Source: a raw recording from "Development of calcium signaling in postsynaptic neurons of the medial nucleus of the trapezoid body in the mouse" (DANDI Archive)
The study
The MNTB is an auditory brainstem relay of glycinergic neurons, each driven by a giant glutamatergic synapse, the calyx of Held. The authors image calcium in brainstem slices from mice aged one day to three weeks, spanning hearing onset (about day 12), while giving transmitter receptor agonists or trains of electrical stimuli.

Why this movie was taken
It is one of many recordings made to compare calcium signalling across ages; it was not chosen for what it shows and may be uneventful. Male mouse, postnatal day 15, electrical stimulation at 50 Hz; stimulus times are not stored. Widefield GCaMP fluorescence, brighter when calcium rises. Left: fluorescence, not corrected for bleaching. Right: dF/F against each pixel's running 40 s median after removing a linear trend, lightly smoothed; dark grey is no change, black -1.6%, white +4.7%. Slow or sustained changes are suppressed there; paired light and dark edges suggest tissue movement, and horizontal bands or uniform shifts may be optical. Every second raw frame is shown, about 2 s apart, 0 to 238.6 s, pixels binned 4x4. No motion correction; scale not recorded; the picture may be rotated or mirrored.

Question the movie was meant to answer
Does calcium in MNTB neurons change during 50 Hz stimulation at this age, and if so, in which cells, when and for how long?

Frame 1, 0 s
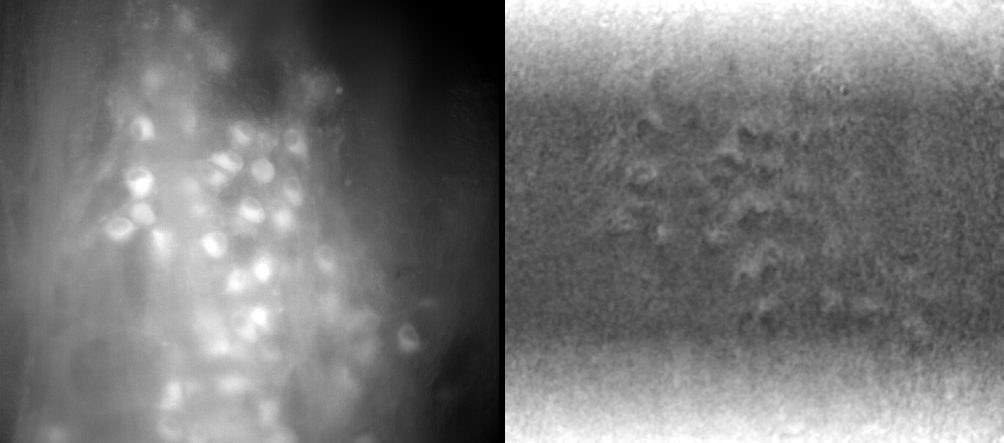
The principal neurons of the MNTB sit here in a loose cluster, round cell bodies that GCaMP fills in the cytoplasm; in several a dimmer interior, probably the nucleus that GCaMP largely stays out of, leaves a ring or crescent. Diffuse glow between them probably combines out-of-focus somata, processes and neuropil. In this nucleus, each neuron is normally driven by one calyx of Held, whose glutamate opens AMPA and NMDA receptors and triggers spikes. Calcium can then enter through voltage-gated channels and NMDA receptors, while buffers, pumps and exchangers clear it. By P15, just after hearing onset, other work shows faster, briefer synaptic currents and strong potassium conductances that keep spikes short, so 50 Hz is a rate the synapse should follow easily. The test is whether such firing still loads the soma with enough calcium to see.

The cells appear to be at baseline now. Brightness differs between somata, but that may reflect expression or depth as much as resting calcium. In dF/F no soma brightens as a whole; the paired light and dark rims around several suggest a slight tissue shift, and the bright bands crossing tissue and empty background alike are optical, so neither is evidence of firing.

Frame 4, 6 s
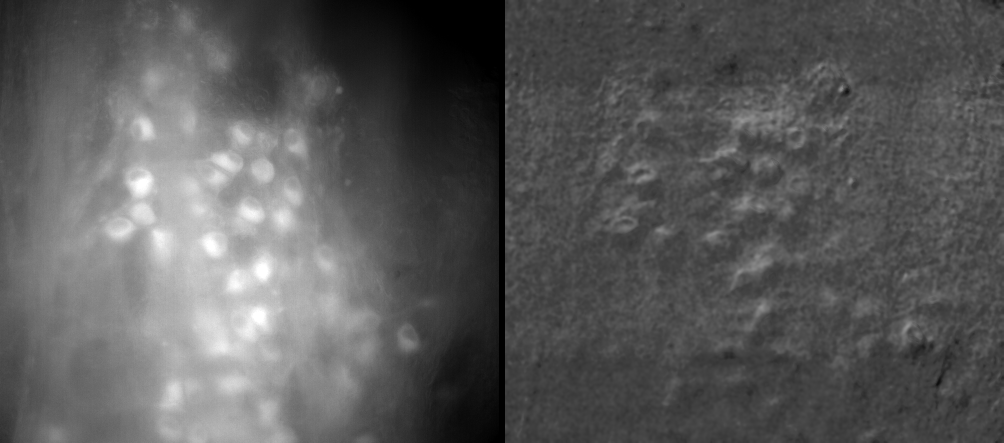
The principal neurons still appear to be at rest: over these 6 s no soma brightens throughout its cytoplasm, and their raw fluorescence stays steady. What strengthens in dF/F is a rim pattern, light on one side of many somata and dark on the other, running in much the same direction across the cluster. A few cells, including the isolated neuron at the edge of the nucleus, show more complete ring outlines. Calcium diffusing through a spiking soma should lift most of its cytoplasm rather than trace its edges, so slight drift, perhaps with a small focus change, explains this better. The optical bands are gone by 4 s without any matching change in the cells.

Either the stimulus has not begun, or any response is too small to separate from movement. Isolated spikes cannot be excluded, because short action potentials admit little calcium and their transients could fade between frames 2 s apart.

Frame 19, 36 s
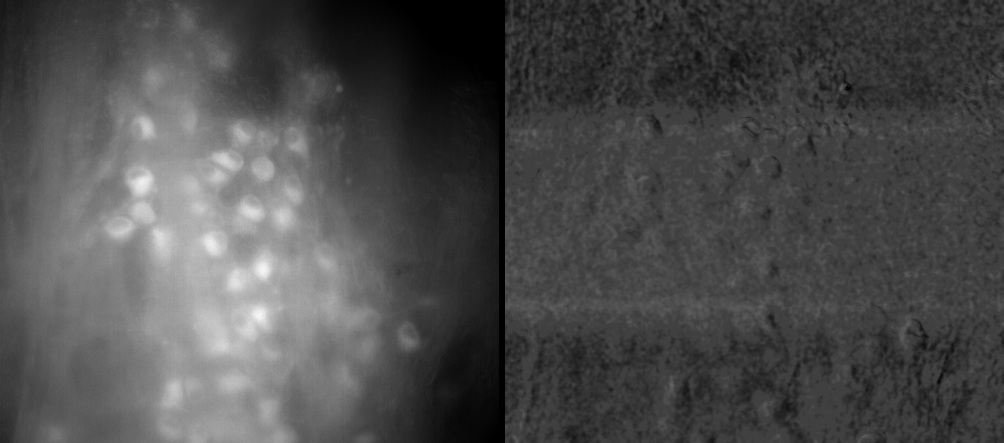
The principal neurons still give no recognisable calcium response. Across these 30 s no soma brightens throughout its cytoplasm and then decays, and the same cells keep their relative raw brightness. Instead, the light rims reverse: many somata carry dark crescents from 12 to 20 s, then faint light outlines at 26 s, and these largely fade by 32 to 36 s. The isolated neuron reverses too, as a nearly complete ring, and a small bright speck beyond the cluster changes with the cells. Such shared, edge-bound reversal fits the slice shifting or changing focus better than calcium falling and rising in each neuron.

The strong brightening at 12 and 16 s spans empty background, so it is optical, but it could mask a rise of a percent or so. Either no train has been delivered, or these P15 neurons cleared or limited calcium well enough to leave no lasting somatic signal. Without stimulus times, the recording cannot yet separate these possibilities.

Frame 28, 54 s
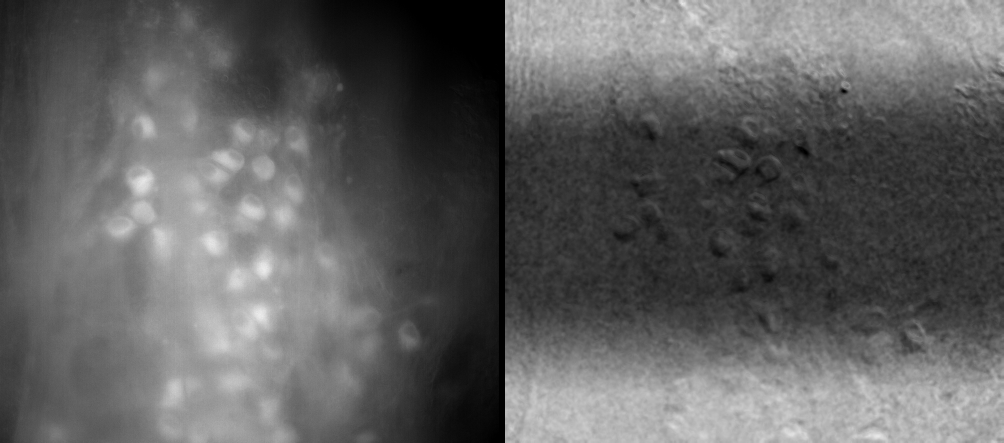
The principal neurons remain without a recognisable calcium response. From 40 to 48 s they are close to baseline, with only faint edge traces, and even at 52 s most somata are indistinguishable in dF/F from the neuropil around them. That local comparison argues against a sizeable, lasting calcium load, whatever the overall brightness does.

At 54 s many somata abruptly gain light and dark edges, with the dark crescents mostly on the same side. The isolated neuron and the bright speck beyond the cluster change too, so the slice has probably shifted again within about 2 s. A train that raised somatic calcium should instead lift the cytoplasm of the driven cells, and none fills in. The simultaneous broad brightening above and below the cluster crosses empty background, so it is optical rather than neuropil activity.

Whether this jolt coincides with a stimulus cannot be told; a delayed or sustained somatic rise in the coming frames would be needed to suggest that.

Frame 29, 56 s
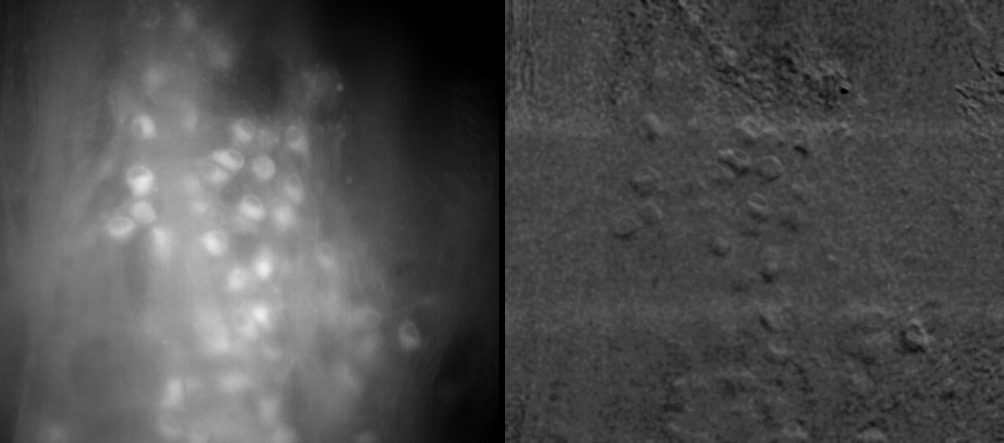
The principal neurons still show no calcium rise that I can separate from movement, and the delayed somatic response that might have followed the jolt at 54 s has not appeared by 56 s. With the broad optical brightening gone, the neuropil and most cell interiors sit close to baseline. The same somata keep light edges on one side and dark crescents on the other, as do the isolated neuron and the textured tissue beyond the cluster. One or two cell bodies look faintly lighter inside, but each is paired with a dark crescent, as expected if a bright soma has moved slightly.

The persistence of these edges suggests that the slice settled in a slightly new position rather than springing back. If a 50 Hz train did arrive around 54 s, it left no obvious calcium load in the somata 2 s later; a small or brief transient could still be hidden by the shift or missed between frames.

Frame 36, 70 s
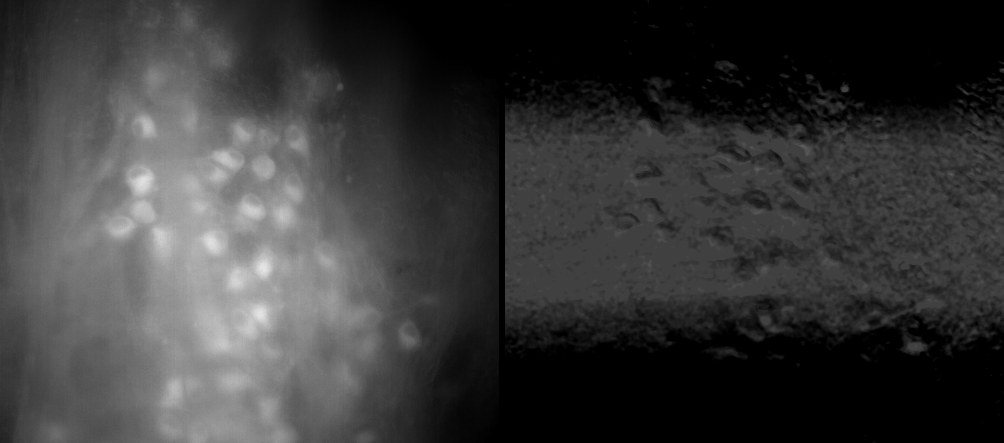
The principal neurons still show no clear calcium rise; the slice moves back about as far as it moved at 54 s, then sets off the other way again. The earlier rims fade by 60 s. By 64 s many somata carry dark crescents on one side and light patches on the opposite side, roughly reversing the 56 s pattern. This persists through 66 and 68 s and weakens by 70 s, as the slice passes back through its earlier position and gathers speed, while raw somatic brightness stays much the same. Neurons loaded with calcium by a train should brighten through their cytoplasm, not darken along a shared side.

The isolated neuron is the nearest thing to a candidate, with a compact light patch from 64 s. However, fine fibre-like streaks beside it and the speck beyond the cluster lighten too, so displacement is likelier than firing; once the frames are aligned on the cells, none of the sharply focused somata stands out from its surroundings.

The outer tissue swings from bright to black together with empty background, an optical change that makes somata there unreadable by 70 s. A small response could be hidden, and a link between this movement and stimulation remains unproven.

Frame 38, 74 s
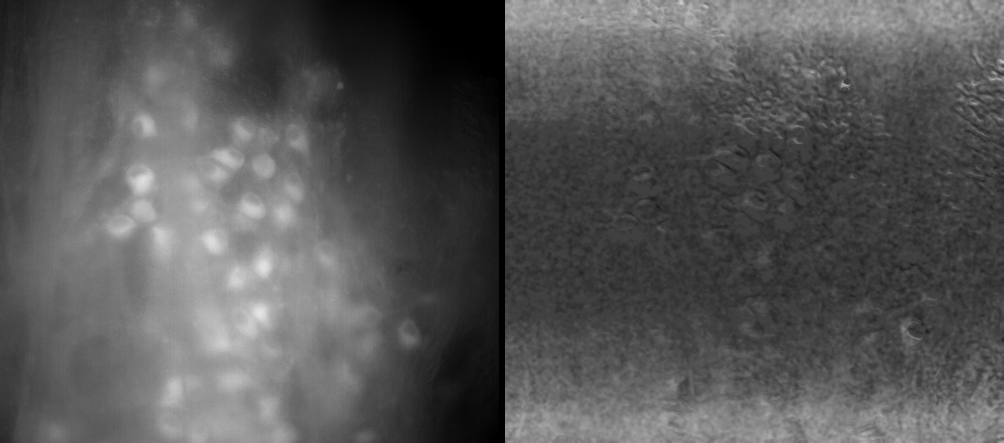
The principal neurons still show no calcium rise; their rims are fading because the slice is sliding through its average position, not because it has come to rest. Between 70 and 74 s the tissue moves by about a twentieth of a soma diameter, on top of a similar slide just before. The dark crescents on many somata weaken by 72 s. At 74 s they have given way to thin, mostly light outlines around cell bodies whose interiors match the nearby neuropil. If the earlier darkening had been calcium falling in these cells, recovery should have filled the cytoplasm rather than traced its border.

The isolated neuron now looks less like a responder: its compact light patch has become a crescent and partial ring, with fine streaks still beside it, as expected from displacement. The finely textured tissue beyond the cluster carries paired light and dark edges as well.

The outer tissue jumps from black to bright within 2 s, together with empty background, so this is optical rather than a wave of neuropil activity. Somata there were unreadable at 72 s; those near the middle were not, and they give no sign of a lasting calcium load.

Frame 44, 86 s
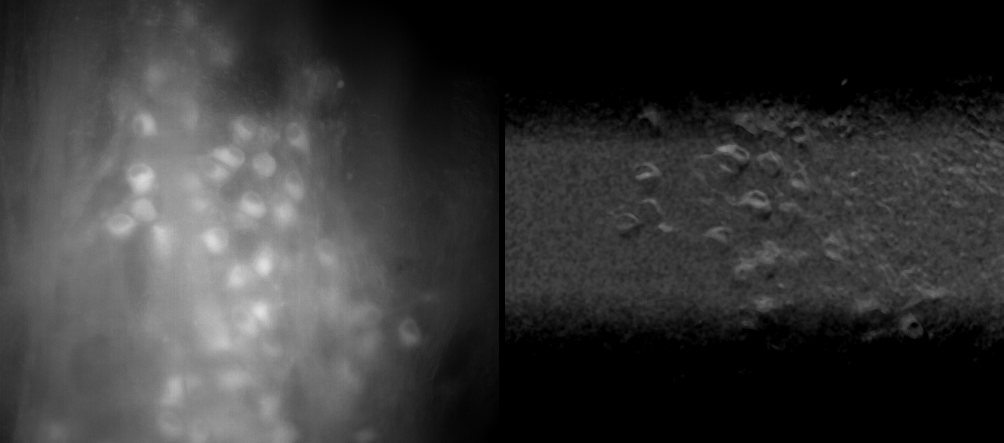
The principal neurons now show their most widespread dF/F change so far, and a small calcium rise can no longer be dismissed as easily. From 76 s many somata lighten together, and by 78 to 80 s several show cytoplasm-like rings or caps with little matching darkness, much as a modest calcium load outside the nucleus might look.

The next frames weaken that reading. By 82 and 84 s the same cells carry dark crescents, mostly on a shared side opposite the light caps. The isolated neuron, the speck beyond the cluster and the fibrous tissue gain paired edges too. A gradual build over about 6 s also suits slow slice drift or refocusing better than a 50 Hz train, which would probably load a soma faster.

By 86 s the contrast in central cells has weakened but not gone, while optical darkening hides the outer somata. Movement probably dominates; a small calcium component remains possible.

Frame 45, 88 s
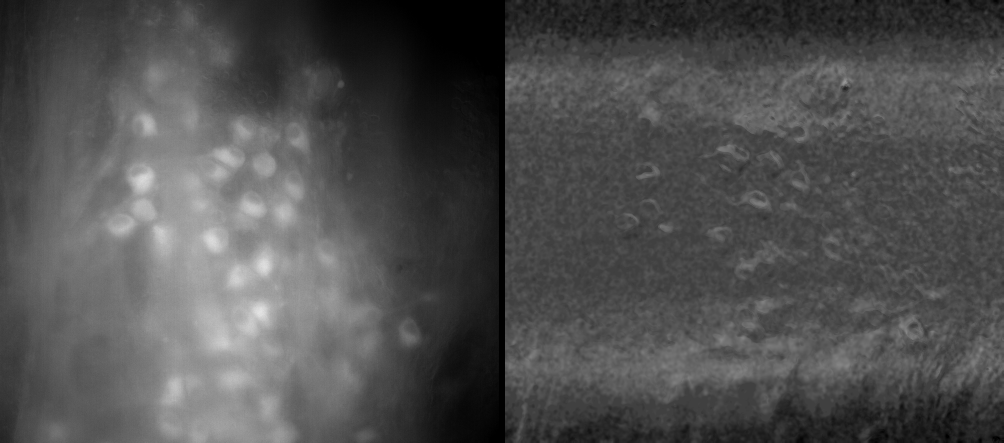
The principal neurons show no new calcium rise. The contrast that built up from 76 s keeps fading: the dark crescents on the central somata have nearly gone, while the thin light arcs and caps remain in the same cells. Calcium slowly being cleared after a modest load could also fade this way. However, that should leave a dimming cytoplasm-wide signal, whereas these arcs follow only part of each cell, and the isolated neuron keeps its partial outline too. The long slide of the slice stopped by about 84 s, with only a slight backward creep since, which explains the fading better.

The tissue above and below the central cells goes from black to lighter than baseline within 2 s, again including empty background, so this is optical rather than neuropil firing. The outer somata can be seen again, but none stands out as a filled cell body. Some patches around the far somata are flat at zero change: there the tissue sits exactly at its own running median, so the flatness is not saturation.

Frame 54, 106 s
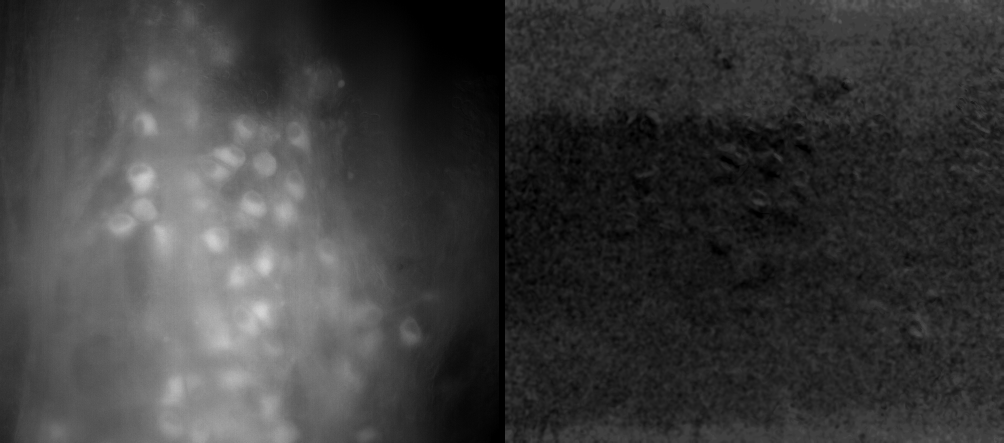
The principal neurons give another brief, weak candidate signal, but not a clear calcium response. After the thin outlines at 92 s, compact light patches appear at several somata and the isolated neuron by 94 s, sharpen at 96 s and mostly fade by 100 s. A modest calcium load being cleared could follow that course. However, most patches cover only part of a cell; one is wedge-shaped with a thin tail, where neighbouring somata meet. The speck beyond the cluster and the streak beside the isolated neuron lighten too, and the slice is creeping sideways meanwhile. When the frames are aligned on the cells, no soma gains more than about a quarter of a percent over its surroundings at 94 to 96 s, so displacement is likelier.

By 104 s the field darkens across cells and empty background, an optical drop rather than calcium falling. Dark patches and light edges at many somata persist at 106 s, suggesting renewed displacement, though the drop could mask a small rise. The broad zones flat at zero change are places where that frame is itself the running median, so they give no evidence for or against a response.

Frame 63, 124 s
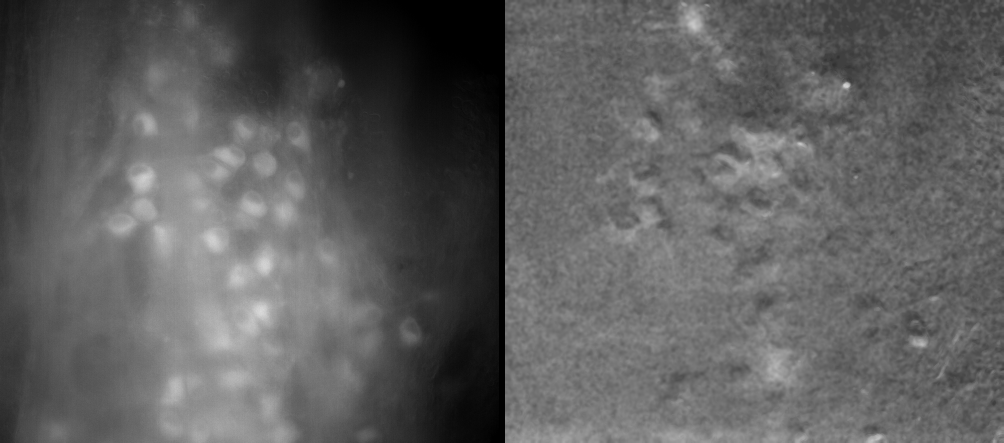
A brief local signal appears in the MNTB that movement does not explain, and it is the best calcium candidate so far. Within 2 s, at 122 s, a diffuse patch lights up beyond one end of the main cluster and a weaker one between the upper central somata; at 124 s the central patch has strengthened and a third stands out beyond the other end. At their peaks they are roughly 0.6 to 1% brighter than before relative to nearby tissue, and the best isolated is about 1.4 soma diameters wide, blurred, and fixed in place. Calcium rising in out-of-focus somata, dendrites or neuropil would look like this. The slice hardly moves over these frames, and the patches remain when the frames are aligned on the cells, while the soma edges vanish.

The sharply focused somata take little part, with most staying within about 0.15% of their surroundings, so their dark interiors and caps reflect the slow drift. The isolated neuron does not rise either. The bright speck brightens too, and an optical ghost or something drifting past above the tissue cannot be excluded. In P7 slices from this dataset the whole field brightens at about 122 and 182 s, probably after trains at fixed times; a train just before 122 s would therefore fit here, but is unproven.

From 108 to 118 s the whole field darkens, cell-poor tissue included, then climbs over several seconds; this is probably optical, though it would mask a modest diffuse response.

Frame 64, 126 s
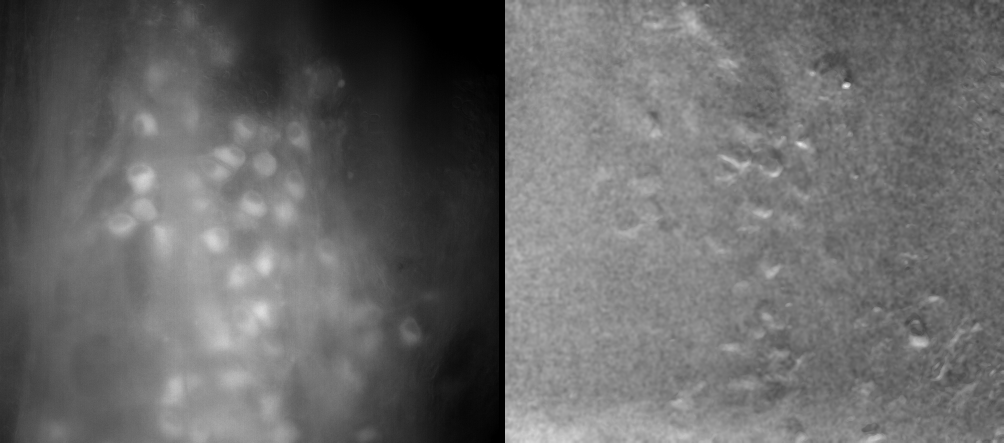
The local signal of 122 to 124 s ends within 2 s. The patch beyond one end of the cluster and the one between the central somata are almost gone at 126 s, and the third, beyond the other end, keeps less than half of its brightness. A rise complete within 2 s, about two frames long, and a fall as quick as this would suit a short burst of calcium entry with fast clearance at P15. Movement does not explain the loss: the slice shifts less between 124 and 126 s than in almost any other step, and the patches disappear in aligned frames as well. A passing optical artefact remains the main alternative, particularly as some tissue near the bright speck is now slightly darker.

The principal neurons in sharp focus show no matching rise and fall. The thin arcs on their borders, and the isolated neuron's dark interior and light cap, mark the small offset of the slice from its running position, and stand out now that the diffuse glow has gone. One central soma beside the vanished patch is about 0.3% above its surroundings, close to the limit of what can be trusted.

The rest of the field goes on brightening, cell-poor tissue included, so that is probably optical.

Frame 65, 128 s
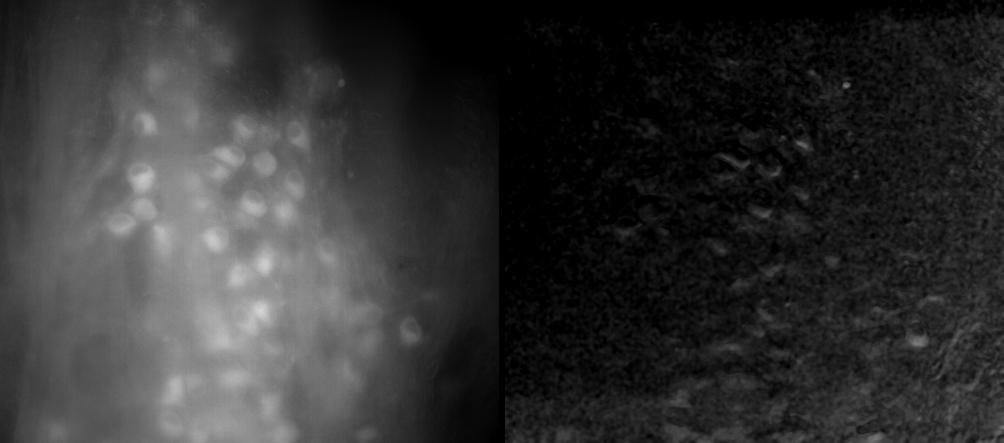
The principal neurons show no new calcium response that can be recognised. The darkening of about 2.4% that sweeps the field within 2 s includes cell-poor tissue and empty background, and it is the mirror image of the brightening that preceded it, so it is an optical drop, not calcium being cleared from many cells at once. The diffuse patches of 122 to 124 s do not return.

Beneath the drop, the thin arcs on the central somata and at the junction where neighbours meet stay in much the same places, as do the isolated neuron's light cap, the nearby fibres and the bright speck. The slice has nevertheless begun to move again, by about 0.4 of a picture element, or 2% of a soma diameter, after lying almost still since 120 s. Small rises of 0.3 to 0.5% in a few blurred somata at the lower end of the cluster come with this movement and are too weak to count as responses.

Much of the tissue is below the display limit, so falls are unreadable in dF/F, and a diffuse rise of about a percent in the neuropil could be missed.

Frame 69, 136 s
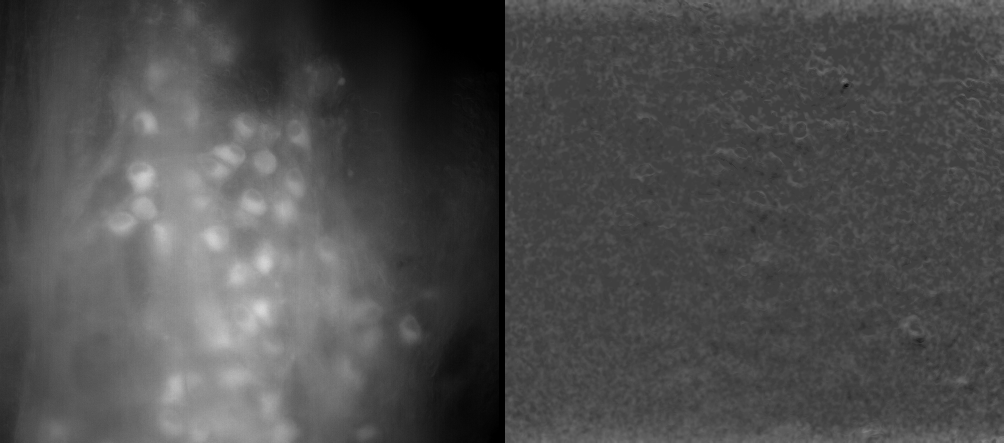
The principal neurons end this interval close to baseline, with no lasting calcium load. The optical drop deepens at 130 s, hiding the flank somata, then lifts by 134 to 136 s across cells and empty background alike, so this is not calcium recovering in the neurons.

The one candidate is at 132 s, when several central and flank somata look lighter than the neuropil around them, some as patches and others as concentric outlines. A small, quickly cleared calcium rise could do this, but the structure near the bright speck shows similar outlines, and in aligned frames the somata gain no more than about 0.3%, so movement or refocusing is likelier. At 134 s the somata stand out mainly because they are flat at zero change, so they cannot be read as active.

By 136 s only faint outlines remain. The speck has turned dark, and the isolated neuron's light cap has become a partial ring with a dark lower edge. The slice has been sliding steadily since 128 s, by about 7% of a soma diameter in 8 s, which explains why these edges keep changing.

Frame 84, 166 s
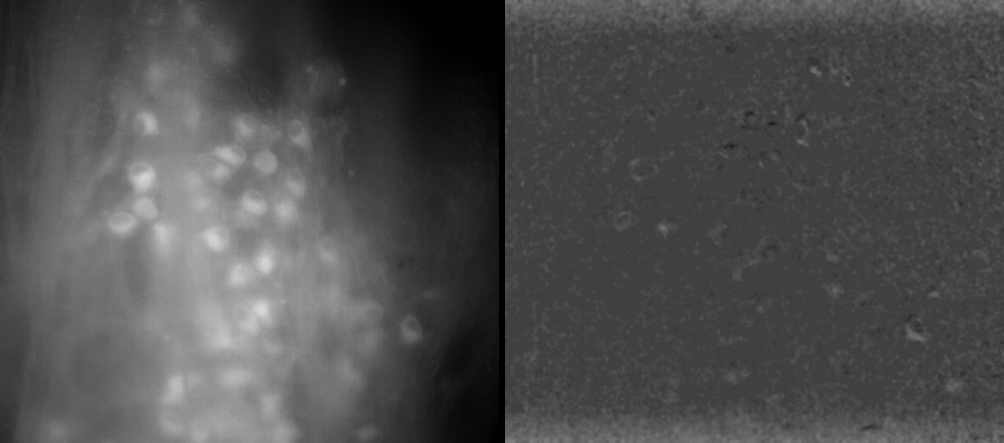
The principal neurons still show no calcium rise that clearly fills a soma, though a few now carry unusually persistent local signals. They stay near baseline at 140 s. At 146 s the darkening is again partly optical, but slanted light and dark edges across the cluster, with the speck turning from dark to light, go with a sideways shift of the slice.

From 152 to 160 s, two somata hold narrow light slivers in the same places, while neighbours show partial caps. Calcium cleared slowly after a train could last that long, but it should spread through the cytoplasm. The slivers occupy only a narrow strip of each cell, probably near the border between nucleus and cytoplasm, where a small refocus would change brightness most.

By 166 s one sliver has given way to a dark mark and the other to a faint ring outline, after the slice shifts again at about 162 s. One flank soma has a compact new patch from 164 s. It survives aligning the frames on the cells, at about 0.5% above the local surroundings, so sideways displacement alone does not explain it. Several other somata, mostly blurred ones, rise by about 0.3% at the same time, and the build-up over several seconds is slow for a 50 Hz train. A small change of focus with the shift is therefore likelier, but a weak calcium rise remains possible.

